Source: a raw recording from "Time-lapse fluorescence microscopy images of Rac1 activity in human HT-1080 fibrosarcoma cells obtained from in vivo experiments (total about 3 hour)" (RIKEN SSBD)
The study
The authors image Rho GTPase activity and cell shape in human HT-1080 fibrosarcoma cells during random migration, using CFP/YFP FRET biosensors. The archive's 'in vivo' is taken to mean living cells in culture.

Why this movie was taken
It is one of two recordings, one with a Rac1 and one with a Cdc42 sensor, in different cells with separate ratio scales. No drug or stimulus is recorded. Raichu-type sensor, collagen-coated glass and widefield imaging are inferred. Three panels show the same field, 147 µm wide (0.49 µm per pixel). Left: phase contrast. Middle: sensor YFP emission (inferred FRET channel), mainly reflecting sensor amount, not activity. Right: YFP/CFP ratio, from blue (2.28 or less, lower Cdc42 activity) to red (3.01 or more, higher), black where fluorescence is weak. The ratio is relative and unreliable at dim edges, thin fibres and specks outside the cell; cells with little or no sensor do not show in it. 120 frames, every 2 min, 0 to 238 min; time since plating unknown. Contrast is fixed; channels were smoothed before the ratio, without bleaching or bleed-through correction or time binning.

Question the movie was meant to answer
How is Cdc42 activity distributed in a migrating cell over time, and how does it relate, if at all, to changes in cell shape?

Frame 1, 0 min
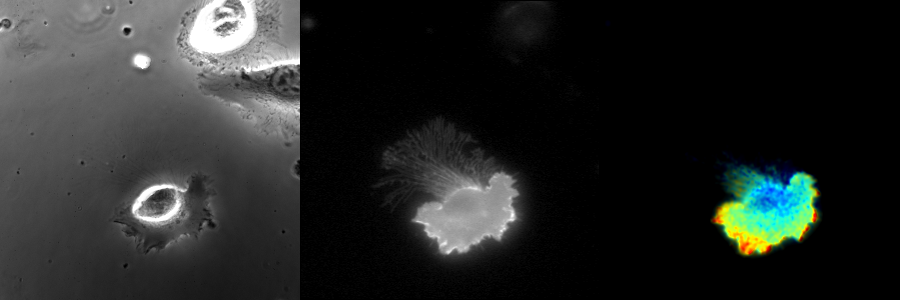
An HT-1080 fibrosarcoma cell is already polarised at the start, and Cdc42 activity follows that axis. Its rear has left a fan of branching retraction fibres, membrane tethers still stuck to the substrate and clearest in the sensor's YFP emission, so the cell has probably just pulled away from that ground. On the opposite side it spreads a broad, thin lamella with a scalloped margin, while the thick cell body, haloed in phase contrast, sits close to the fibres.

Cdc42 is a membrane-associated switch: GEFs load it with GTP, GAPs turn it off. In other work, active Cdc42 drives actin assembly through N-WASP and Arp2/3 or formins, and helps set polarity through PAK and PAR proteins. In a Raichu-type sensor, GTP loading makes the Cdc42 module bind its effector domain, raising the YFP/CFP ratio.

Here the ratio is lowest over the cell body, intermediate across the lamella and highest in patches at its outer margin, especially at protruding corners. The very rim and the fibres are dim, so values there are less secure. The neighbouring cells carry little sensor.

One frame cannot show whether those corners are advancing; the movie will test whether active patches precede, accompany or follow changes in shape.

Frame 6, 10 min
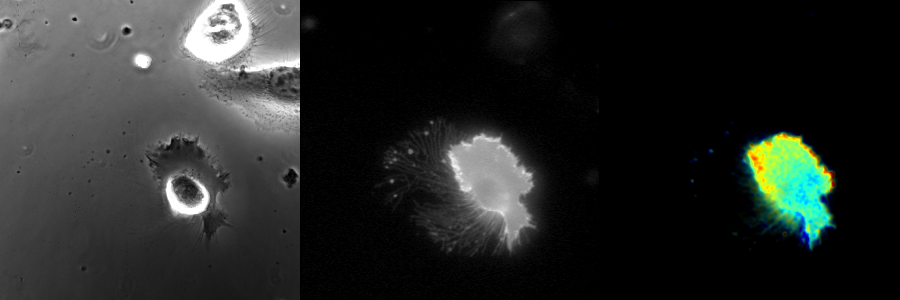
The cell has reversed its polarity within 10 minutes, and Cdc42 activity has moved with the new front. The corner beside the first fibre fan extended slightly with a high ratio at 2 min; by 4 min its ratio had fallen while the tip was still out, and it then withdrew, leaving a second fan of retraction fibres. Meanwhile a small active patch appeared on the former rear side at 4 min, becoming a rounded lobe by 6 min and a broad lamella by 8 min. The old front stayed active until 6 min, lost activity at 8 min while still spread, and is now a narrow tail with the lowest ratio.

So activity fell before retraction, whereas at the new front activity and protrusion rose together, with no lead resolvable at 2 min. Competing fronts probably drew on shared polarity factors or membrane tension until one won, with RhoA-driven contraction perhaps pulling in the loser; neither is imaged. The first frame's low cell-body ratio vanished by 2 min, so it was not a stable feature.

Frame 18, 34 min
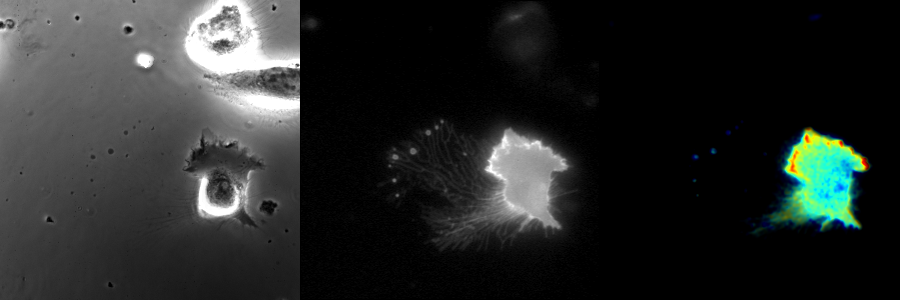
The cell never settles on one front: it repeatedly moves its Cdc42-active margin round its edge, and the shape follows. By 14 min the tail has withdrawn and the lamella facing the neighbouring cells has lost activity while still spread; by 18 min that margin has retracted, again with the ratio falling first. Meanwhile an active lobe on the opposite side widens into a new lamella, whose activity later splits between two ends.

At 30 min both ends are strongly active as the cell stretches between them. The end nearer the fibre fans loses activity first: at 32 min it is still anchored at full reach, but it has thinned and its ratio has dropped from about 2.86 to 2.67. By 34 min it has snapped in by about 30 µm, leaving tethers. The fall took less than 2 min, so even a strongly active end can shut down and fail quickly. High Cdc42 marks protrusive ends but does not secure them; adhesion strength and contractile tension, neither imaged, probably decide which survives. A narrower active rim now faces the neighbours, and the body ratio has dropped.

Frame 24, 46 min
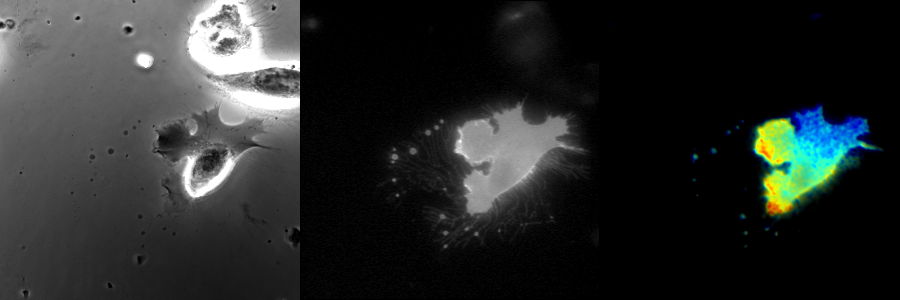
The cell is reversing again, moving Cdc42 activity from the neighbour-facing lamella to two new fronts on the fibre side. By 36 min the remaining rear had snapped in, leaving more tethers. A small lobe, already highly active when first seen at 38 min, then grew out where the fibres join the cell; adhesions left there probably eased re-spreading. A second active lobe formed on the adjacent flank by 42 min, and both are now broad and active almost throughout.

The neighbour-facing lamella dims from its interior first, keeping only active rim patches at 42 min. These are nearly gone by 44 min, while it is still spread, and by 46 min its edge has hollowed between points. Its outer corner advanced while active, dimmed at 44 min and has since shrunk to a spike, supporting activity loss before retraction. Nearness to the neighbours may have favoured shutdown, as in contact inhibition, but earlier fronts failed elsewhere too, so competition between fronts remains sufficient.

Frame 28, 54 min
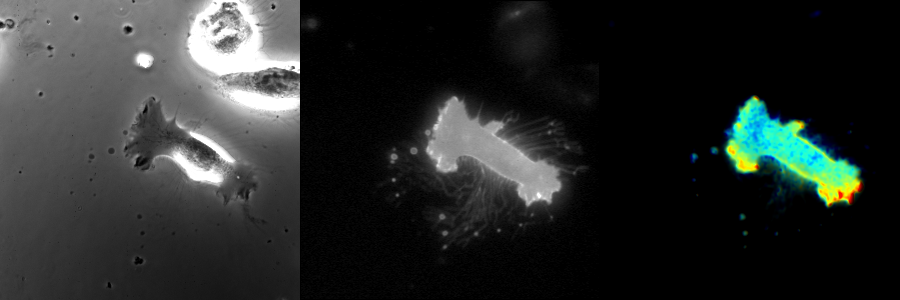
The cell swaps one failing front for another and ends stretched between two Cdc42-active ends. The low-activity, neighbour-facing lamella collapses by 48 min, leaving tethers. Beside the base of its former spike there is already a small, intensely active lobe, which spreads into a ruffling front by 52 min. Retraction there may have freed membrane and actin, with remaining adhesions helping it re-spread; the ratio again rises with protrusion, not measurably before it.

Of the two fibre-side lobes, the older one, which had grown out among the tethers, loses much of its activity by 48 min while still largely spread, then shrinks into tethers by 52 min. It was far from the neighbours, so contact is not needed for a front to fail; competition with the new lobe is plausible. The flank lobe widens even as its interior ratio falls, keeping activity mainly at one corner. A dim interior therefore does not itself mean imminent retraction; loss at the margin may matter more.

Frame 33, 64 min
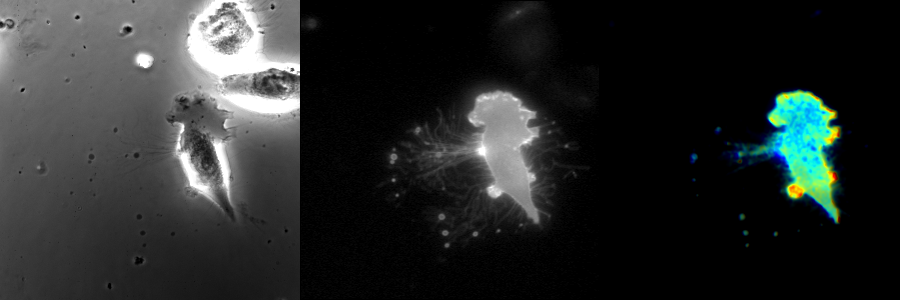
The cell abandons both ends of its stretched axis and makes a Cdc42-active flank its new front. A small protrusion there, facing the neighbours and already active-edged at 54 min, widens into a broad lamella by 60 min. Its interior ratio then falls while the rim stays active, as expected if Cdc42 is loaded at the advancing membrane. It grows toward the neighbours, so proximity alone does not shut a front down.

The fibre-side lobe loses activity in stages: one corner dims at 56 min and thins to a spike, and the remaining margin dims by 62 min, still spread and anchored. By 64 min it has snapped in, leaving a bundle of tethers, which supports marginal loss before collapse. The opposite end contradicts any strict rule: it narrows while its small lobes remain highly active, becoming a tail by 64 min. Contractile tension probably overpowers weakly attached protrusions there. A bump seen near that tail at 62 min is now a rounded, active lobe, perhaps a new front or a bleb.

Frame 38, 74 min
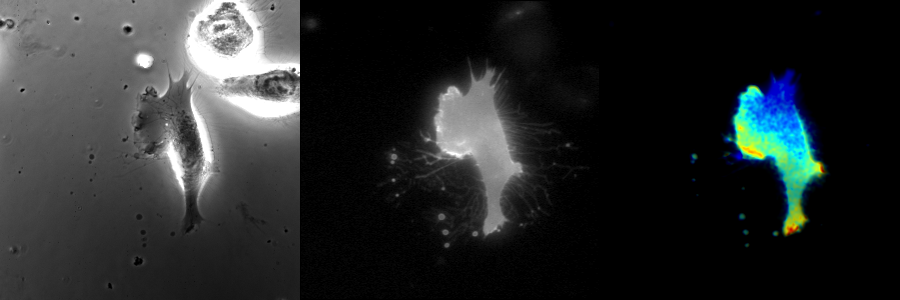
The cell turns Cdc42 off in the lamella facing its neighbours and builds a new front toward the fibre side. The lamella's interior and neighbour-side margin dim by 66 min, still spread, and that side hollows at 68 min. The adjacent lobe thins to a spike while its tip is active, dims at 70 min and is withdrawn by 72 min, leaving tethers.

The lamella's far end does not fit so simply: it creeps on by several micrometres between 68 and 72 min despite low activity, ending in spikes. Residual actin growth or Rac1 may carry such an edge for a while, so marginal loss does not stop protrusion at once.

Meanwhile the fibre-side edge advances with a persistently active rim, becoming a broad, ruffling lobe; again neither leads. The rounded rear lobe flattened and spread rather than retracting, so it was a protrusion, not a transient bleb. It stays highly active while its neck thins, probably under tension between competing ends.

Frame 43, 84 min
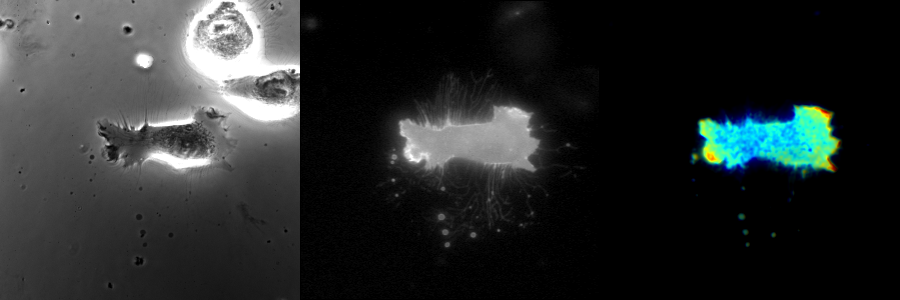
The cell turns its axis by roughly a quarter turn, ending stretched between two Cdc42-active ends. The low-activity, spiked end of the old lamella has snapped in by 76 min, leaving tethers, so its late creep only delayed collapse. The rear lobe loses its peak activity as it thins to a spike, with no order resolvable, and is withdrawn by 78 min.

Beside its base, the small active bump on the flank splits into two intensely active lobes by 78 min, which merge into a broad front with an active rim by 82 min. The fibre-side lobe widens opposite it.

A third lobe, between them, gives the clearest case of activity loss first: its tip is active until 78 min, dims at 80 min, reaches the lowest ratio at 82 min while still spread, and is gone by 84 min. Both low-ratio zones vanish with their fronts, suggesting local Cdc42 shutdown, perhaps by GAPs, rather than a cell-wide fall. The fibre-side end has now narrowed but keeps an active corner.

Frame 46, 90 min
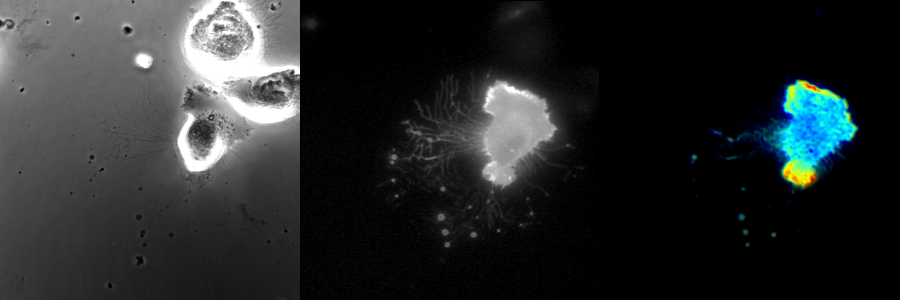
The cell drops its fibre-side end and turns its axis again, with Cdc42 activity now at a neighbour-facing lamella and a small lobe on the opposite side. The fibre-side end loses its active corner by 86 min while still spread as a forked tail. It then snaps in nearly 40 µm by 88 min, leaving a fan of tethers. This again fits marginal Cdc42 loss before collapse, and recoil this fast points to stored tension or RhoA-driven contraction once adhesions gave way. The body is now thick and haloed.

At the opposite end, the active spike rounds into an intensely active lobe by 86 min. By 88 min it has lost most of that activity while still largely spread, its edge hollowing into points, and it is withdrawn by 90 min, so even a strong front can fail within minutes.

The neighbour-facing lamella keeps an active, advancing rim, so proximity does not stop it. The new lobe grew from a modestly active patch that already bulged slightly at 88 min, so no Cdc42 lead is resolvable; it could be a bleb.

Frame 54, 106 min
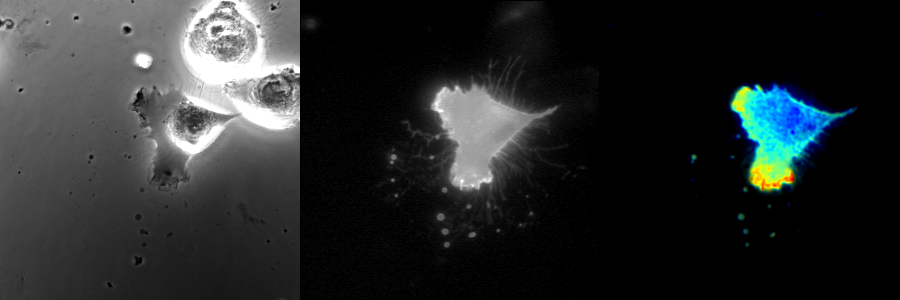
The cell turns away from its neighbours, replacing a failing lamella with Cdc42-active fronts on its free sides. One half of the neighbour-facing margin dims by 92 min while still spread, then is withdrawn by 94 min. The other half stays active until 92 min, reaches the lowest ratio by 96 min, thins to a forked tail by 100 min and is gone by 102 min, leaving tethers. Both support marginal Cdc42 loss before retraction.

The small lobe noted at 90 min flattens and extends, so it was probably not a bleb. At 94 min its tip is still out and only partly dimmed, with a ratio above that of most of the margin, yet by 96 min it has recoiled nearly 20 µm. A complete shutdown is therefore not needed for an end to fail. Active margins then spread beside it and along the fibre-side flank, merging by 100 min into one broad front that splits into two active ends as the edge between them hollows.

A flank lobe with an intensely active tip at 100 min is stretched into a low-activity spike by 106 min, probably losing to tension from the larger fronts.

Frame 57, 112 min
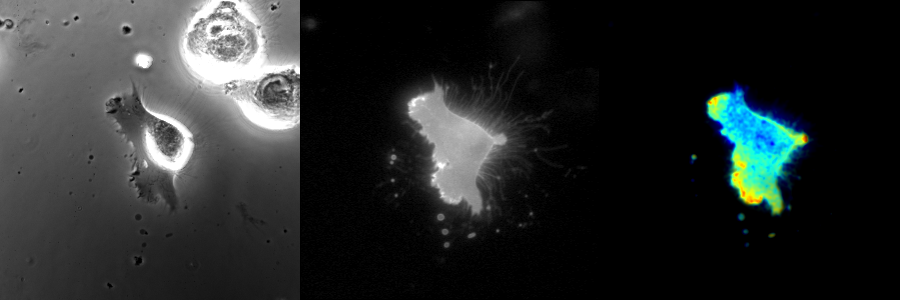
The cell pulls in its rear and keeps its two Cdc42-active fronts on the free side. The spike reaching toward the neighbours is still out at 108 min, with a raised rather than falling ratio (less secure in so thin a process), and by 110 min it has snapped in about 25 µm. That speed and the many tethers left behind support the earlier idea that tension from the fronts, probably with RhoA-driven contraction, tore it free; a fall in activity was not needed, or fell between frames.

Both fronts survive. The larger lobe keeps an active rim, which spreads along its outer flank by 112 min, filling the edge between them. Its rear-side corner breaks into points and thins to a strip as its activity drops, with no order resolvable.

By 112 min a small knob with an intensely active tip projects about 4 µm from the freshly retracted rear. It may be a new front fed by freed membrane and actin, or a bleb.

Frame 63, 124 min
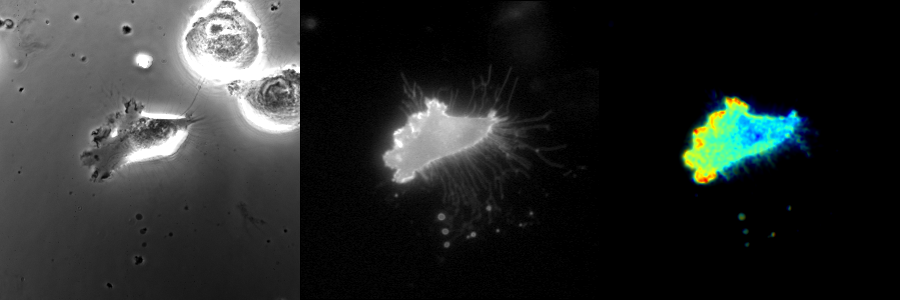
The cell loses both of its free-side fronts and builds one from the edge between them, ending with a single Cdc42-active front facing away from its neighbours and a low-activity tail. That edge hollows by 114 min, but a modestly active bump there becomes a broad lobe by 118 min. Protrusion and activity rise together, then the active margin joins a new flank lobe that appeared by 122 min.

One old front again loses activity first: it extends until 116 min, has a low ratio while still spread at 118 min, and is withdrawn by 120 min, leaving tethers. The other narrows at its neck while its tip is intensely active, then partly dims before thinning to a spike, so tension probably helped it fail.

The rear knob fans into a lobe, so it was not simply a bleb. Its interior dims, and even a small active corner at 122 min is gone by 124 min. The new front probably outcompeted it.

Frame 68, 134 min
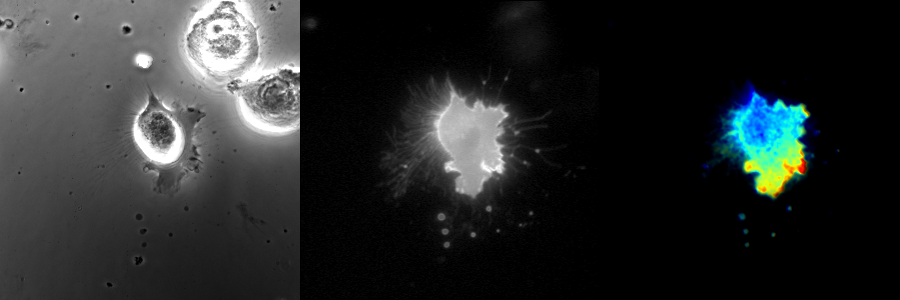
The cell reverses again: the tail-side edge becomes the front, and the front facing away from the neighbours loses Cdc42 activity and collapses. The tail snaps in about 15 µm by 126 min, leaving tethers. The rounded rear already has an active rim then, before a lamella is evident; it becomes an active lobe by 128 min and a broad ruffling front by 130 min. This may be a Cdc42 lead of one frame, though a slight early protrusion at that thick edge could be missed. Freed membrane and remaining adhesions could have helped it re-spread.

The old front fails in two ways. One end creeps out until 128 min while its rim dims, reaches the lowest ratio while still spread at 132 min, and is mostly withdrawn by 134 min. The other narrows while its tip is active, loses that activity at 132 min, then retracts, suggesting tension as well as shutdown. Within the new front, activity now concentrates in the half farther from the neighbours.

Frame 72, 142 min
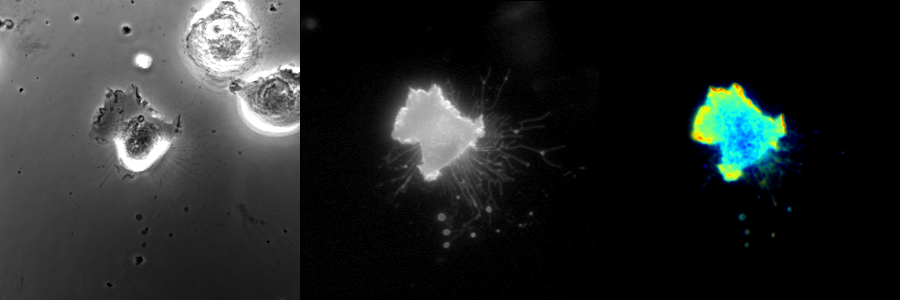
The cell reverses once more, rebuilding a front on the side facing away from the neighbours, which it had just abandoned. A small, fairly active lobe appears there among fresh tethers at 136 min and becomes a broad, active-rimmed lamella by 140 min. The ratio rises with protrusion, and leftover adhesions probably eased the re-spreading.

The opposite front still extends at 136 min, but its intensely active corner is a mostly low-activity spike by 138 min, order unresolved. The rest narrows with an active tip, dims into a tail by 140 min and recoils about 25 µm by 142 min, leaving tethers. Narrowing before shutdown again suggests tension from competing fronts.

The neighbour-facing margin draws in by 140 min and acquires a continuous active rim. Part of that rim was nearly stationary between 138 and 140 min, then advances several micrometres by 142 min, a second possible one-frame Cdc42 lead after 126 min. A small flank lobe survives beside the collapsed tail, less active than before.

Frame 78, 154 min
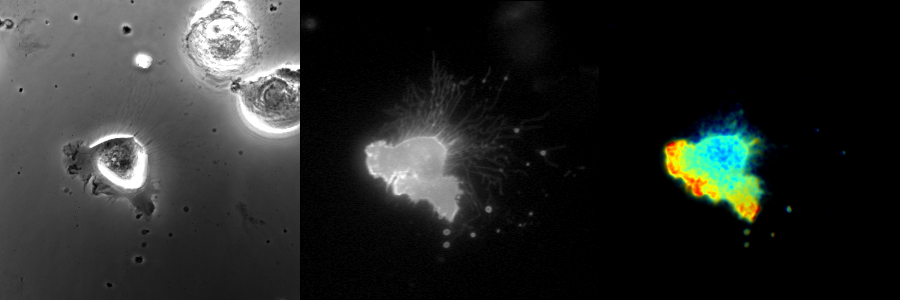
The cell reverses again, building a Cdc42-active front facing away from its neighbours and discarding the lamella growing alongside them. That lamella extends from 142 to 148 min, but part of its active rim loses activity by 144 min without clearly advancing, and hollows by 146 min. The last active corner dims by 148 min and reaches the lowest ratio at 150 min, still spread. It narrows into spikes, then its main body recoils roughly 25 µm by 154 min, leaving tethers. A flank lobe, newly active at 146 min, also dims before it thins and disappears. Both fit marginal Cdc42 loss before collapse, with stored tension probably driving the final snap.

On the opposite side, a small surviving lobe widens among old tethers while intensely active. Next to it, another margin dims by 148 min, but its corner reactivates and spreads by 152 min, so dimming is reversible and does not commit an edge to retraction. The two fronts merge, perhaps reinforced by polarity factors released as competitors failed.

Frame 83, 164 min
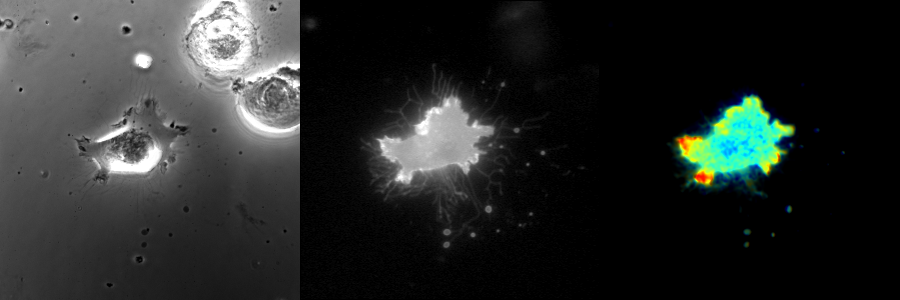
The cell reverses again, giving up the front that faced away from its neighbours and spreading a Cdc42-active lamella from the former rear. That lamella begins as a modestly active bump among fresh tethers at 156 min, becomes an intensely active lobe by 158 min and is broad and active-rimmed by 160 min. Ratio and protrusion rise together, and leftover adhesions probably eased the re-spreading.

The old front fails unevenly. One corner reaches low activity at 158 min, still spread, and is withdrawn by 160 min. Its other corner is strongly active at 160 min yet gone by 162 min, so any fall was missed or not needed. A flank lobe retracts by 156 min; its remnant re-forms as an intensely active lobe, narrows and dims, then snaps in by 164 min, suggesting tension.

By 164 min two intensely active lobes have re-formed on the abandoned side, while the neighbour-facing rim has dimmed though still spread, with parts still edging outward. Activity may be shifting back, but earlier dimming proved reversible.

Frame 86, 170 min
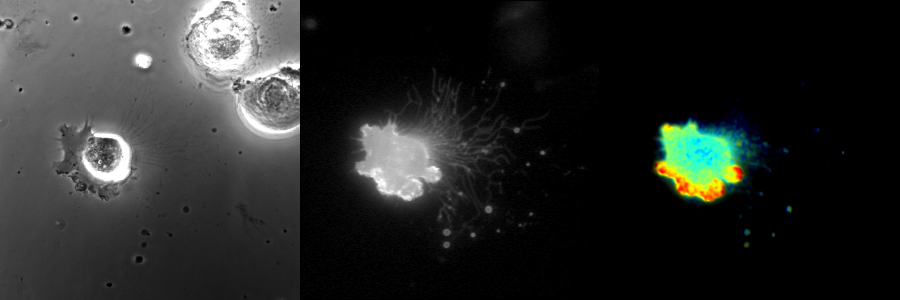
The cell completes the shift suggested at 164 min, consolidating its Cdc42-active front on the side facing away from the neighbours and pulling in the neighbour-facing lamella. The lamella's upper margin reaches the lowest ratio by 166 min while still spread, then shrinks to a point by 168 min, so this time the dimming was not reversed and again came before retraction. Its outer corner behaves differently: the tip becomes intensely active at 166 min with almost no advance while its neck narrows, then becomes low-activity spikes by 168 min. High Cdc42 is therefore not enough to push an edge out, probably when tension opposes it. By 170 min this side has recoiled about 25 µm, leaving a dense fan of tethers and a thick, haloed body.

The two rival lobes widen and merge by 168 min into one broad, active-rimmed front. Activity then concentrates along its flank, while another stretch of its margin dims and hollows slightly. A small, modestly active bump near the rear at 168 min has become an intensely active rounded lobe, either a new front or a bleb.

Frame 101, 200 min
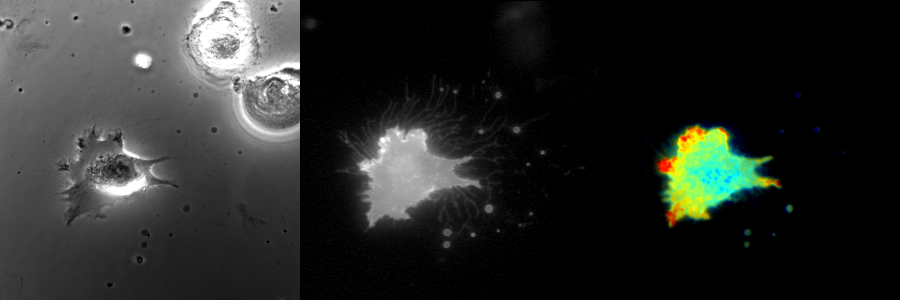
The cell passes through several polarity states, ending with a Cdc42-active front facing away from its neighbours and a forked tail on the other side. By 174 min the broad front of 170 min has lost most of its marginal activity while part of it is still spread; by 176 min it is a spike, withdrawn by 178 min. The rounded rear lobe has meanwhile fanned into an intensely active lamella, so it was a new front rather than a bleb. It too fails in stages: its ratio falls from 176 min, it is a thin, low-activity spike, still anchored, at 182 min, and it recoils about 30 µm by 184 min, leaving tethers. Dimming and narrowing go together, so tension from the broad opposing front may have driven both.

The opposing front follows the same pattern: by 190 min part of it has narrowed and reached the lowest ratio while still extended, and it is withdrawn by 192 min.

That withdrawn edge gives a further possible Cdc42 lead. It keeps drawing in until 196 min while its rim ratio climbs from about 2.4 to 2.7; only then does it advance, about 3 µm by 198 min and 6 µm more by 200 min, as an active lobe. Some of the early rise may simply reflect the thick body edge replacing a dim lamella. One tail tip also reads high, less securely because it is thin.

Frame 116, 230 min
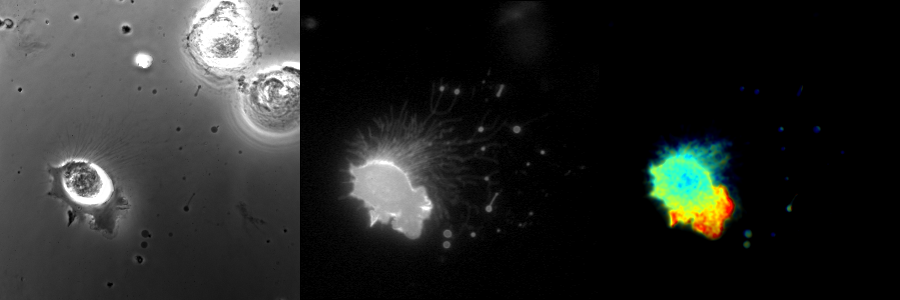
The cell keeps exchanging fronts, and most of those it discards lose marginal Cdc42 activity shortly before they snap in. At 202 min the active corner facing away from the neighbours has thinned and dimmed while still stretched out, and by 204 min it is gone. The forked tail has snapped in by 202 min, and a new active lobe buds from that edge by 204 min.

An active-rimmed lamella on the adjacent flank dims by 206 min with its edge still out, and collapses into tethers by 208 min, while a broad active front re-forms on the side just abandoned. The lobe on the tail side is stretched into a low-activity tail by 210 min and snaps in by 212 min. The broad front then dims in its turn: by 216 min its margin is hollowed between still-anchored points, and by 218 min most of it is withdrawn.

Active lobes have meanwhile returned at the collapsed flank and the former tail. The flank lamella is broad but active only in patches at 224 min, low throughout by 226–228 min while still spread, and recoils by more than 25 µm by 230 min, leaving a dense tether fan and a thick, haloed body. The tail is withdrawn by 226 min, and an intensely active lobe has appeared beside its base; by 230 min it is the main front. Retained adhesions and freed membrane may favour such re-spreading.

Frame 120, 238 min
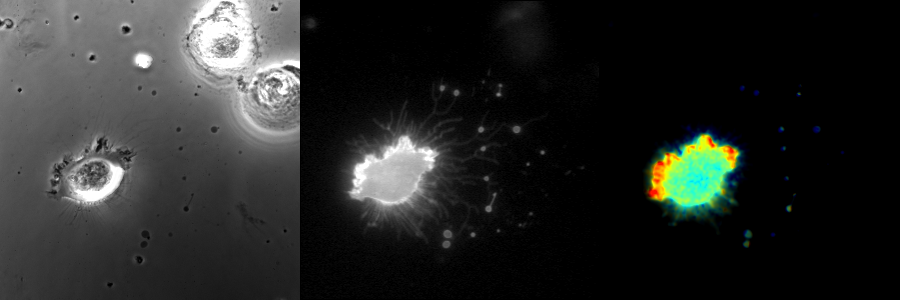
The cell reverses a last time, moving Cdc42 activity from its newest lobe, round both flanks, to the edge that had just recoiled into the dense tether fan. At 232 min the lobe breaks into separate active margins while a small patch bulges on the tethered edge. By 234 min active patches ring most of the cell, suggesting several fronts competing before one side wins. The tethered edge then advances about 10 µm as ruffling, active-rimmed lobes, ratio and protrusion rising together, probably helped by retained adhesions.

The old lobe keeps one active corner at 234 min, is low-activity but still extended in spikes at 236 min, and has recoiled about 15 µm by 238 min, leaving tethers: activity loss before the final recoil again. A neighbouring lobe, intensely active at 234 min, partly dims before it too withdraws.

Over the whole movie, high Cdc42 marks protruding margins without securing them. Its loss nearly always precedes the final snap, but most such margins are already creeping back by then, so which starts first is not resolved. Any lead over protrusion also remains unproven at 2 min.

